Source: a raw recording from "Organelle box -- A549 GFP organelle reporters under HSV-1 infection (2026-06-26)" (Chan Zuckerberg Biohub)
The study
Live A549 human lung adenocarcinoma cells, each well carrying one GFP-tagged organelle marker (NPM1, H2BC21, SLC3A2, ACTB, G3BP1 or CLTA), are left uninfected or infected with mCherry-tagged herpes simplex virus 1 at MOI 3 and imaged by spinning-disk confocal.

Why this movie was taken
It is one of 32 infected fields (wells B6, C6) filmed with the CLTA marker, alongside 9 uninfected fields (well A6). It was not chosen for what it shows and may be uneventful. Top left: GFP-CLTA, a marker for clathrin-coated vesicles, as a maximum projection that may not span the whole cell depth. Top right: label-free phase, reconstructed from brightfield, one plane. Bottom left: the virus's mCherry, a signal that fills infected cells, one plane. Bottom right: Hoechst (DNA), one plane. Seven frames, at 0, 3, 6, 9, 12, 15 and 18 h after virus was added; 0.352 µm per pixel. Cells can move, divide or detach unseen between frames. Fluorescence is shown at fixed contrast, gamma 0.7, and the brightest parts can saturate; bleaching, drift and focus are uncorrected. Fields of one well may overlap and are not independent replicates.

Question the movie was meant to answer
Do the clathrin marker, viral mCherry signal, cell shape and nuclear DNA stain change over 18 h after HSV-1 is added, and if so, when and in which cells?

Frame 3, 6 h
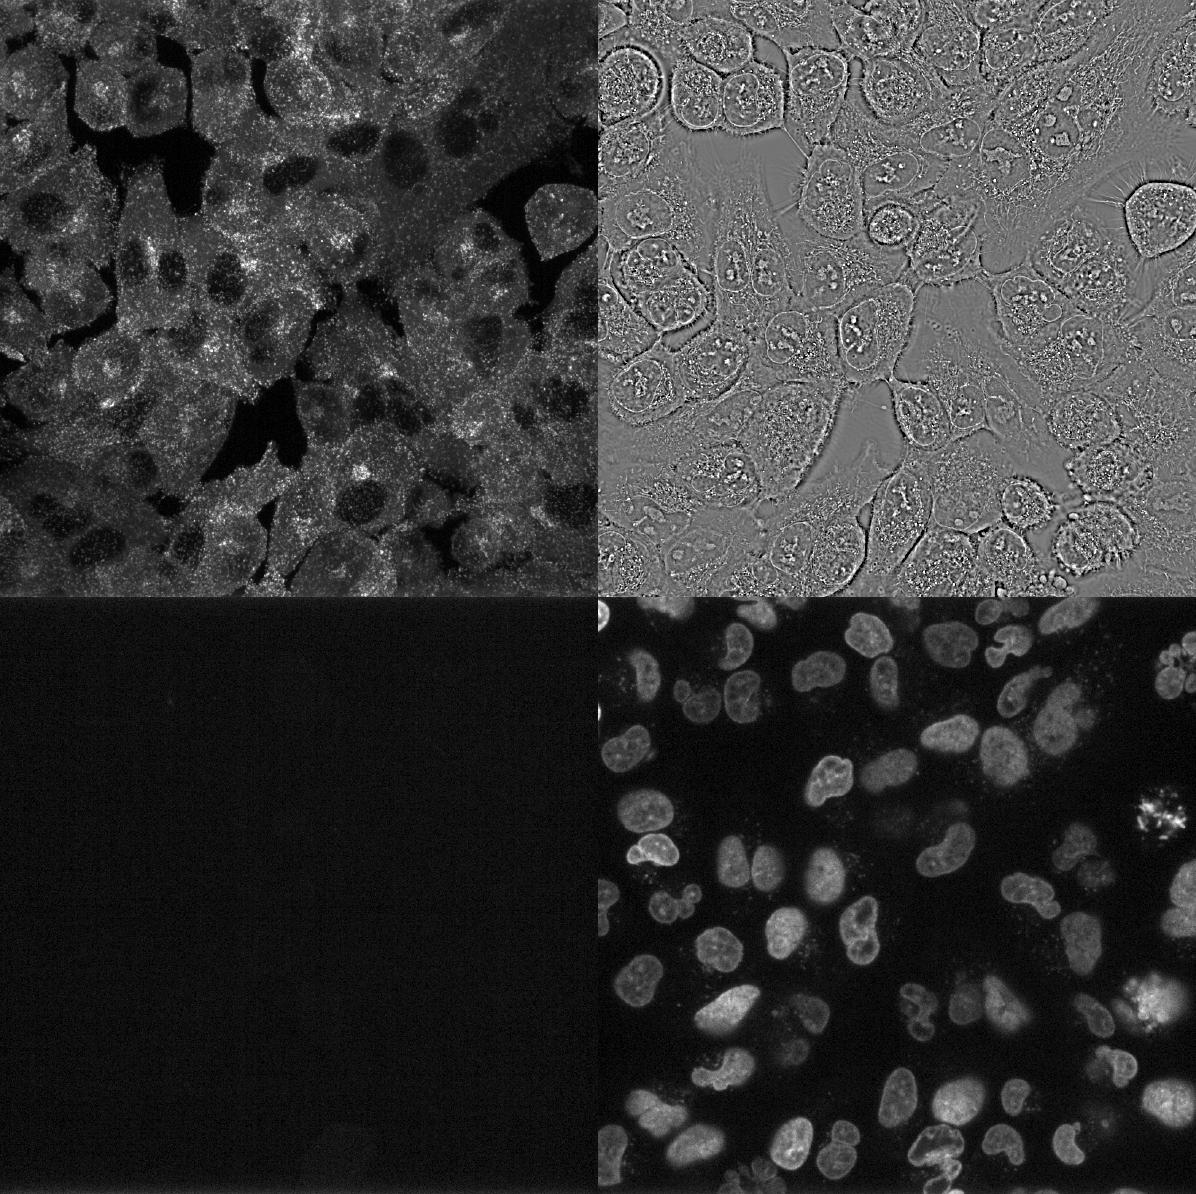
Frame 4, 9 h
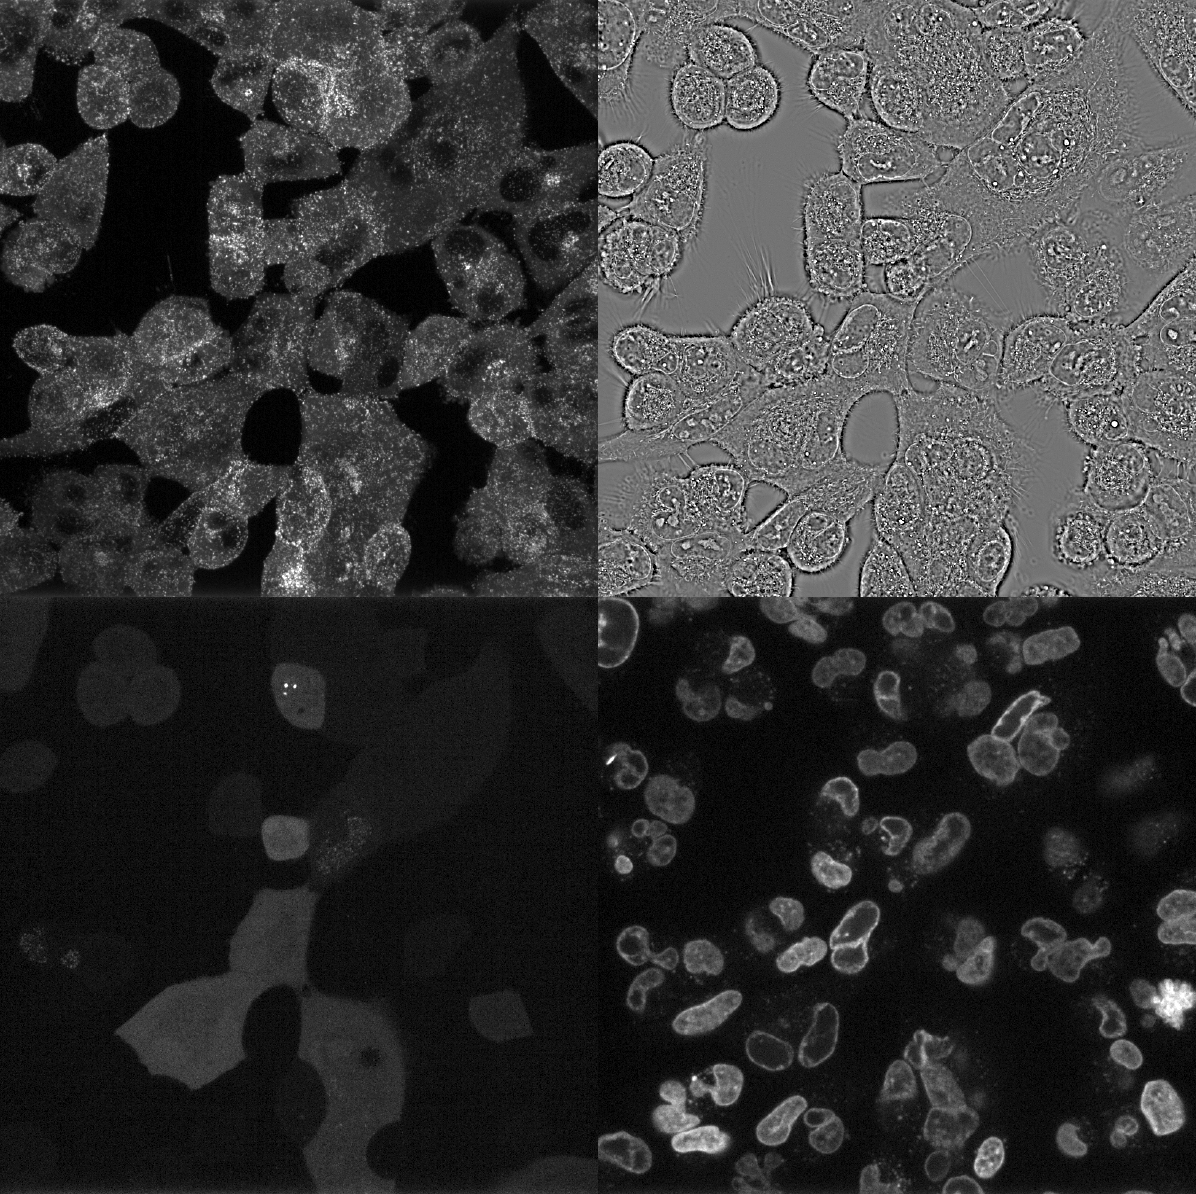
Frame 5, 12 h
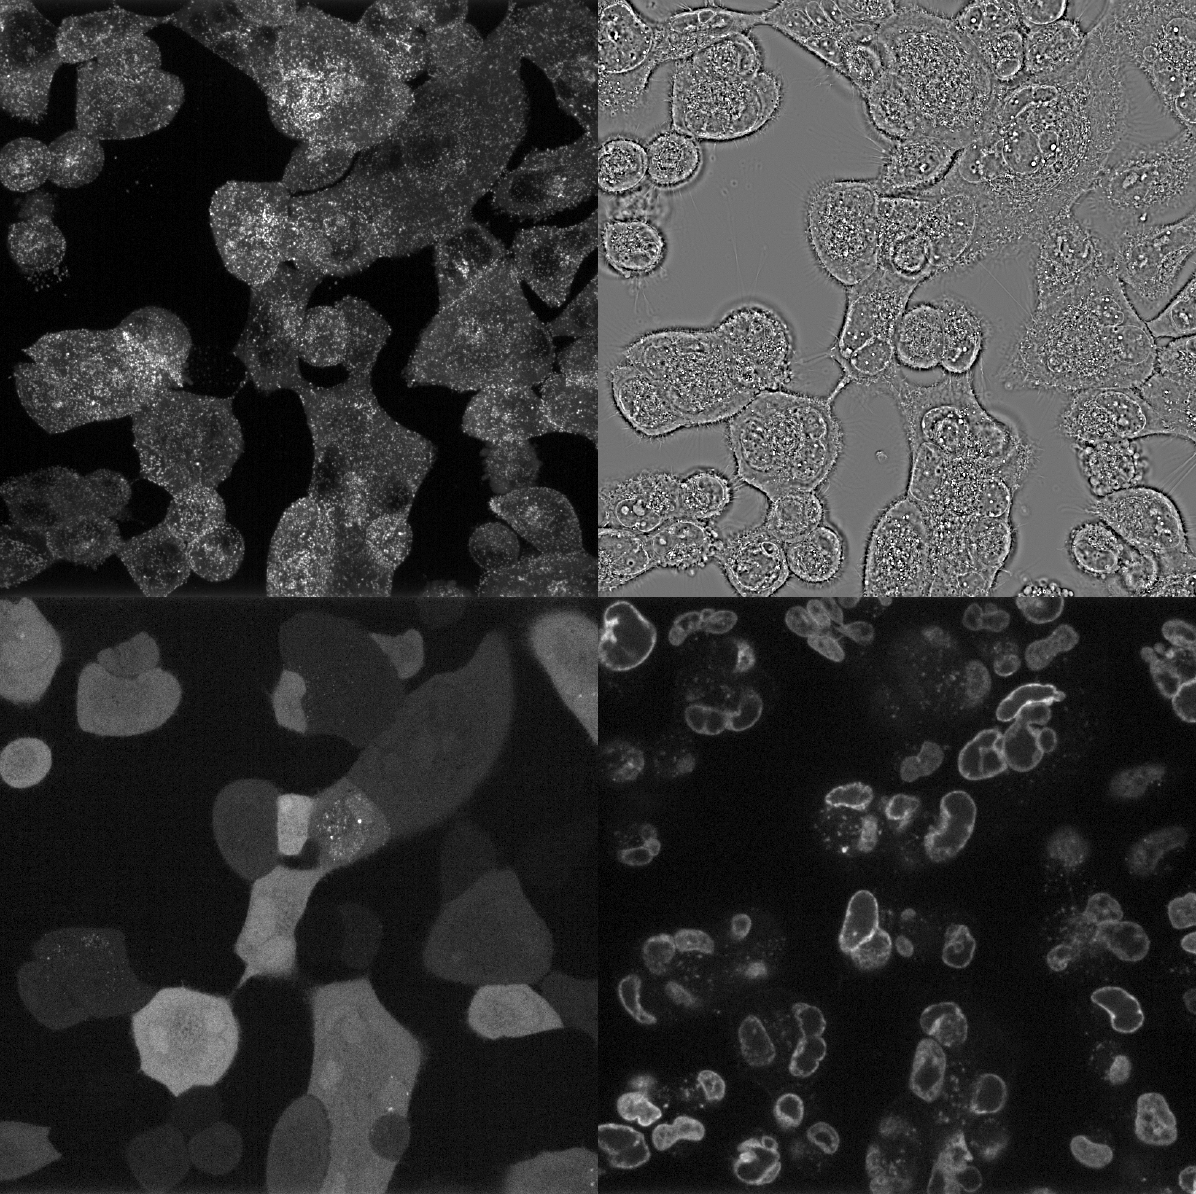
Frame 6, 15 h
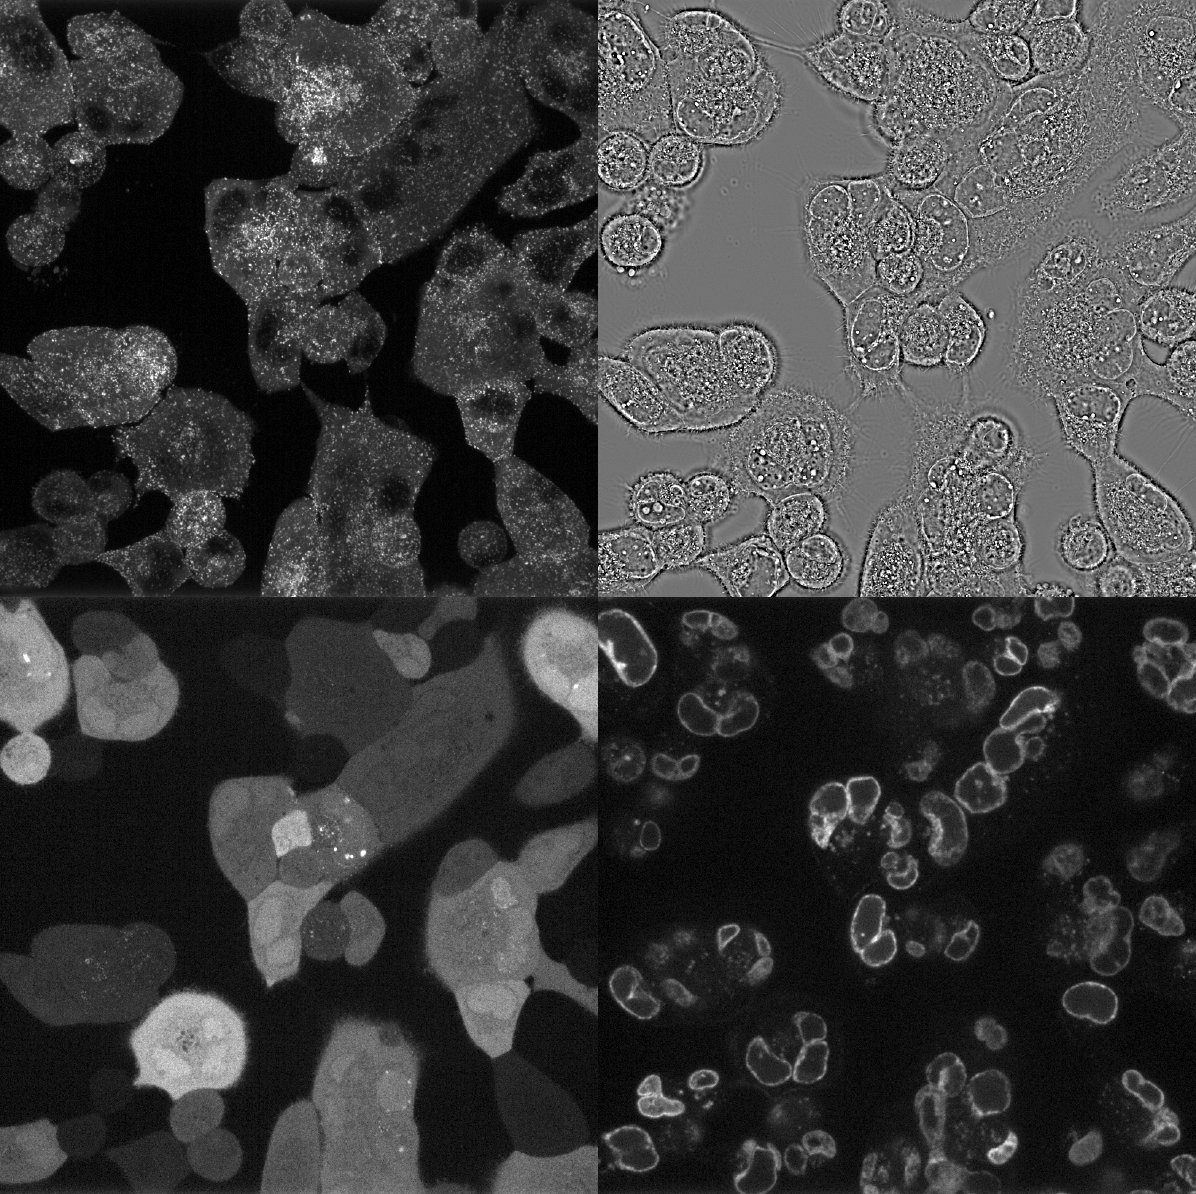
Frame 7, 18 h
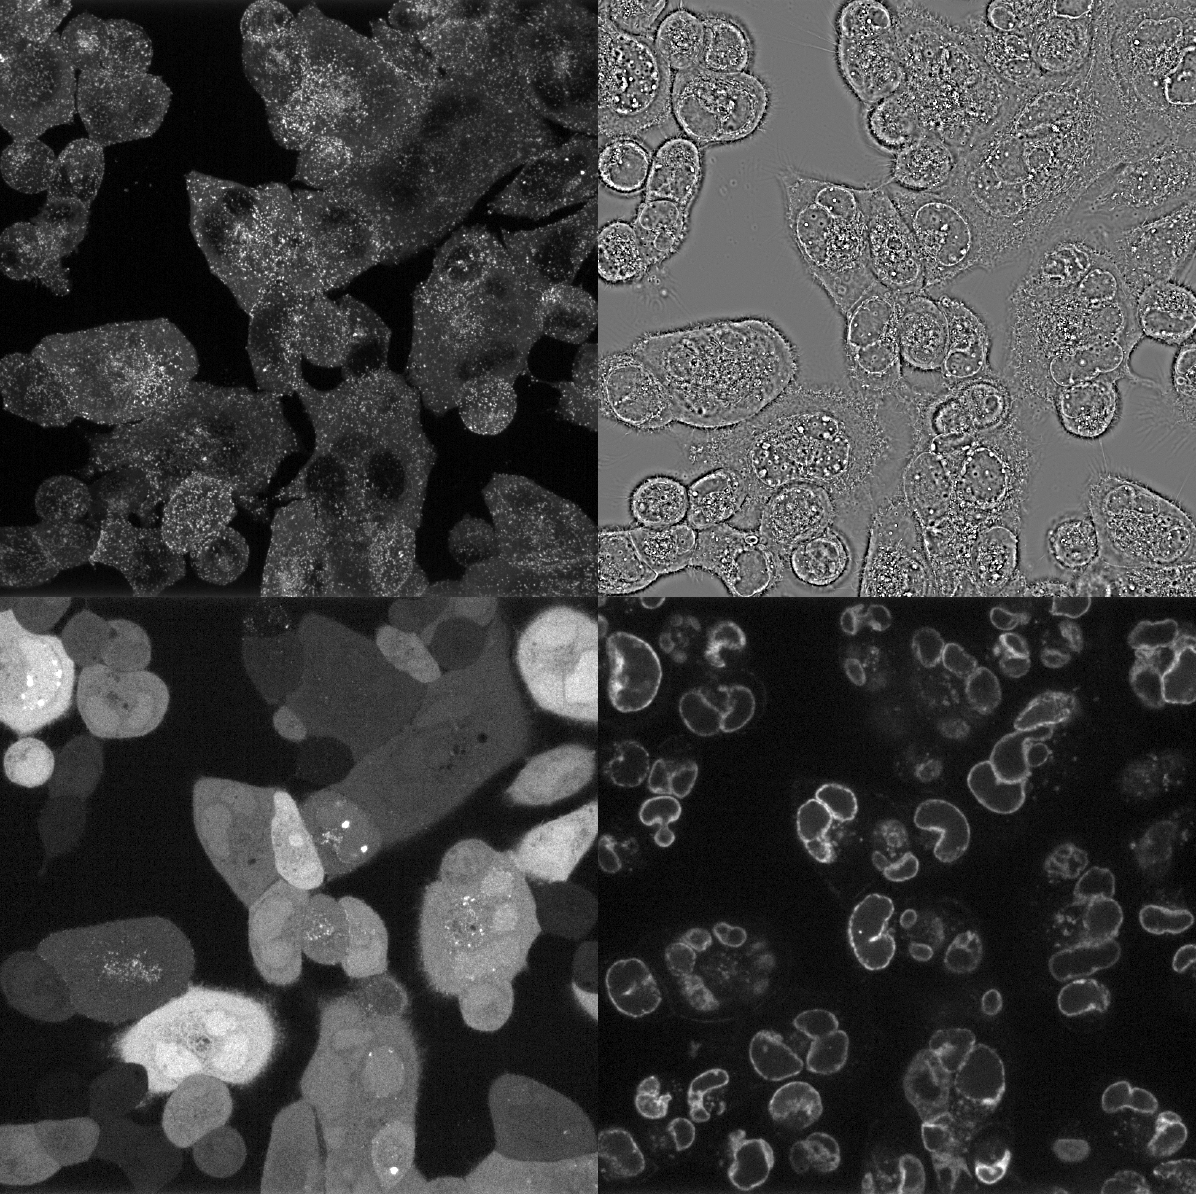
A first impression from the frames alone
MCherry foci favour dim or moderate cells, while the brightest large cell has an mCherry-excluding granular centre between its nuclei. Seen: at 18 h conspicuous foci lie in a nearly negative upper cell, in the dim left cell and in the moderate right body. The strongest expressor instead shows a mottled zone of small dark holes surrounded by nuclei, visible from about 12 h. If foci were set by expression level the order should be reversed. Inference: the two classes could be different stages or routes, such as degradation or uptake in dim cells and a reporter-excluding membrane assembly zone or vacuoles in the bright cell. A bright small cell at the upper left margin also appears to contain foci, so the split is not absolute.

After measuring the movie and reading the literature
Viral red dots do not favour dim cells
In herpes-infected lung cells, red viral dots appeared in 32 of 88 dim, 27 of 58 moderate and 4 of 23 very bright cell regions at 18 h, and because dots are hard to detect in very bright cells, the apparent preference for dim cells is not shown.

Two things could not be tested: what the dots are and what the holes are. There is no capsid, TGN or lysosome stain, and the record does not give the viral construct.

The pictures the reader described are there. At 18 h dots lie in nearly negative, dim and moderate cells, while the brightest large cell has a centre of dark holes that deepen from 0.72 to 0.40 of local brightness between 12 and 18 h. Dots are real signal: 152 detections in this field at 18 h, against 0-3 per frame in two uninfected fields.

The rule does not follow. In four infected fields from two wells, dots were found in 32 of 88 dim, 27 of 58 moderate and 4 of 23 very bright cell regions at 18 h. Density is unrelated to brightness at 9, 15 and 18 h and weakly positive at 12 h. Only the brightest group is low. Pasting real dots from dim cells into other cells showed recovery falling from 96% in the dimmest to 12% in the brightest. Corrected this way, density rises through the moderate cells and is too uncertain above them. Corrected with moderate-cell dots, it is flat, except that the 450-600 group stays low (0.17, interval 0-0.72). That result speaks against my reading: a true deficit in very bright cells remains possible. Nor are dots and holes exclusive; the right multinucleated body has both.

Dots are often nuclear, but less uniformly than examples suggest. Nuclear share exceeded nuclear area in 7 of 17 dot-bearing cells at 9 h, then 25 of 33, 29 of 37 and 25 of 36. Single cells do show grains in virus-cleared nuclei at 9 h, and one later gained a juxtanuclear cluster and large nuclear blobs. This disfavours degradation as the main source of nuclear dots, but not of cytoplasmic clusters. Particulate viral protein is an inference.

Could imaging have produced it? Partly. mCherry is one plane, so dots and holes outside it are missed; size reduction, gamma and clipping compress dots in bright cells; fields may overlap, and 3 h gaps limit tracking. These could produce the ranking, not the dots.

The nearest known case I opened is pseudorabies virus with VP26-mRFP puncta beside a cell-filling reporter (PMC3116869). Tagged HSV-1 VP26 gives grainy nuclei and aggregates (PMC3432071); juxtanuclear assembly compartments are described (PMC12716837). Little is left as new beyond dots in a nominally cell-filling reporter. Knowing the construct, then capsid, TGN and LAMP1 staining with full stacks, would decide.

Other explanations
1. True avoidance of very bright cells: for, 4/23 versus 27/58 and corrected 0.17 [0-0.72] at 450-600. Against, 600-1000 corrected 0.60 [0-2.1] or 1.44 [0-5.0]; wide intervals, few cells. 0.25, undecided.
2. General preference for dim cells (reader): against, flat or rising from 12 to 450 in both corrections. 0.05.
3. More foci with more expression (self-aggregation): for, correction with dim-cell foci rises from 0.54 to 1.85 and a single absolute threshold gives rho 0.24, p=0.002. Against, foci in nearly negative cells; correction with moderate-cell foci is flat. 0.25.
4. Degradation or uptake: for, late juxtanuclear clusters; at 9 h 10/17 foci-positive cells show no nuclear enrichment. Against, nuclear enrichment in most foci-positive cells from 12 h. 0.2 for the cytoplasmic clusters, 0.05 for the nuclear foci.
5. Different stage: for, holes deepen in one cell at 12-18 h. Against, foci and holes in one body at 18 h. 0.2.
6. Noise or bleed-through: 0-3 detections in uninfected fields. <0.03.
7. Holes as overlying cells: likely for large round voids, unlikely for the micron-scale mesh. 0.1.

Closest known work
Nearest: PMC3116869 (opened, passages): pseudorabies VP26-mRFP gives nuclear puncta, later cytoplasmic puncta, while a second recombinant's reporter fills the cell. Same: puncta beside a homogeneous fill. Differs: virus, neurons in vivo, two deliberate known constructs.
PMC3432071 (opened, passages): tagged HSV-1 VP26 gives grainy nuclei, nuclear aggregates and cytoplasmic capsids. Differs: known construct, mainly Vero cells, no comparison with diffuse level.
PMC12716837 (opened, passages): juxtanuclear assembly compartments with tagged capsids and membranes in U2OS at 16 h. Differs: tags and resolution.
Not opened, search openings only: PMC7948757, PMC12153267, PMC5671993 (HSV-1 reporter staging and cell-to-cell heterogeneity), PMC3931630 (mCherry released from a lysosomal fusion).
Left as new: only that, in this dataset, a nominally cell-filling reporter also shows foci in some cells without a negative relation to diffuse level.

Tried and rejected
Low fixed threshold counted shot noise in bright cells. Segment merging collapsed one field at 18 h, so filled unmerged segments were used. A few-patch pasting test was too small and is replaced by a check. My earlier pooled nuclear share (0.56-0.66 versus ~0.2 area) pooled unequal cells and is replaced by per-cell counts: 7/17 at 9 h, hence 'nuclear first' is dropped as a general claim; one field at 9 h had only 0.14 nuclear share. Phase-body test: at 18 h the bodies exceed their own nucleus mean in 10/15 foci-positive nuclei (6/15 at p<0.05) and 31/67 foci-negative ones (4/67); at 12 h only 6/14. It is partly circular, so it is not used as evidence. GFP, phase and Hoechst at holes were small and inconsistent. Scaling the bright cell down with matched noise left its mesh faintly visible, so noise alone does not explain absence of holes in dim cells.

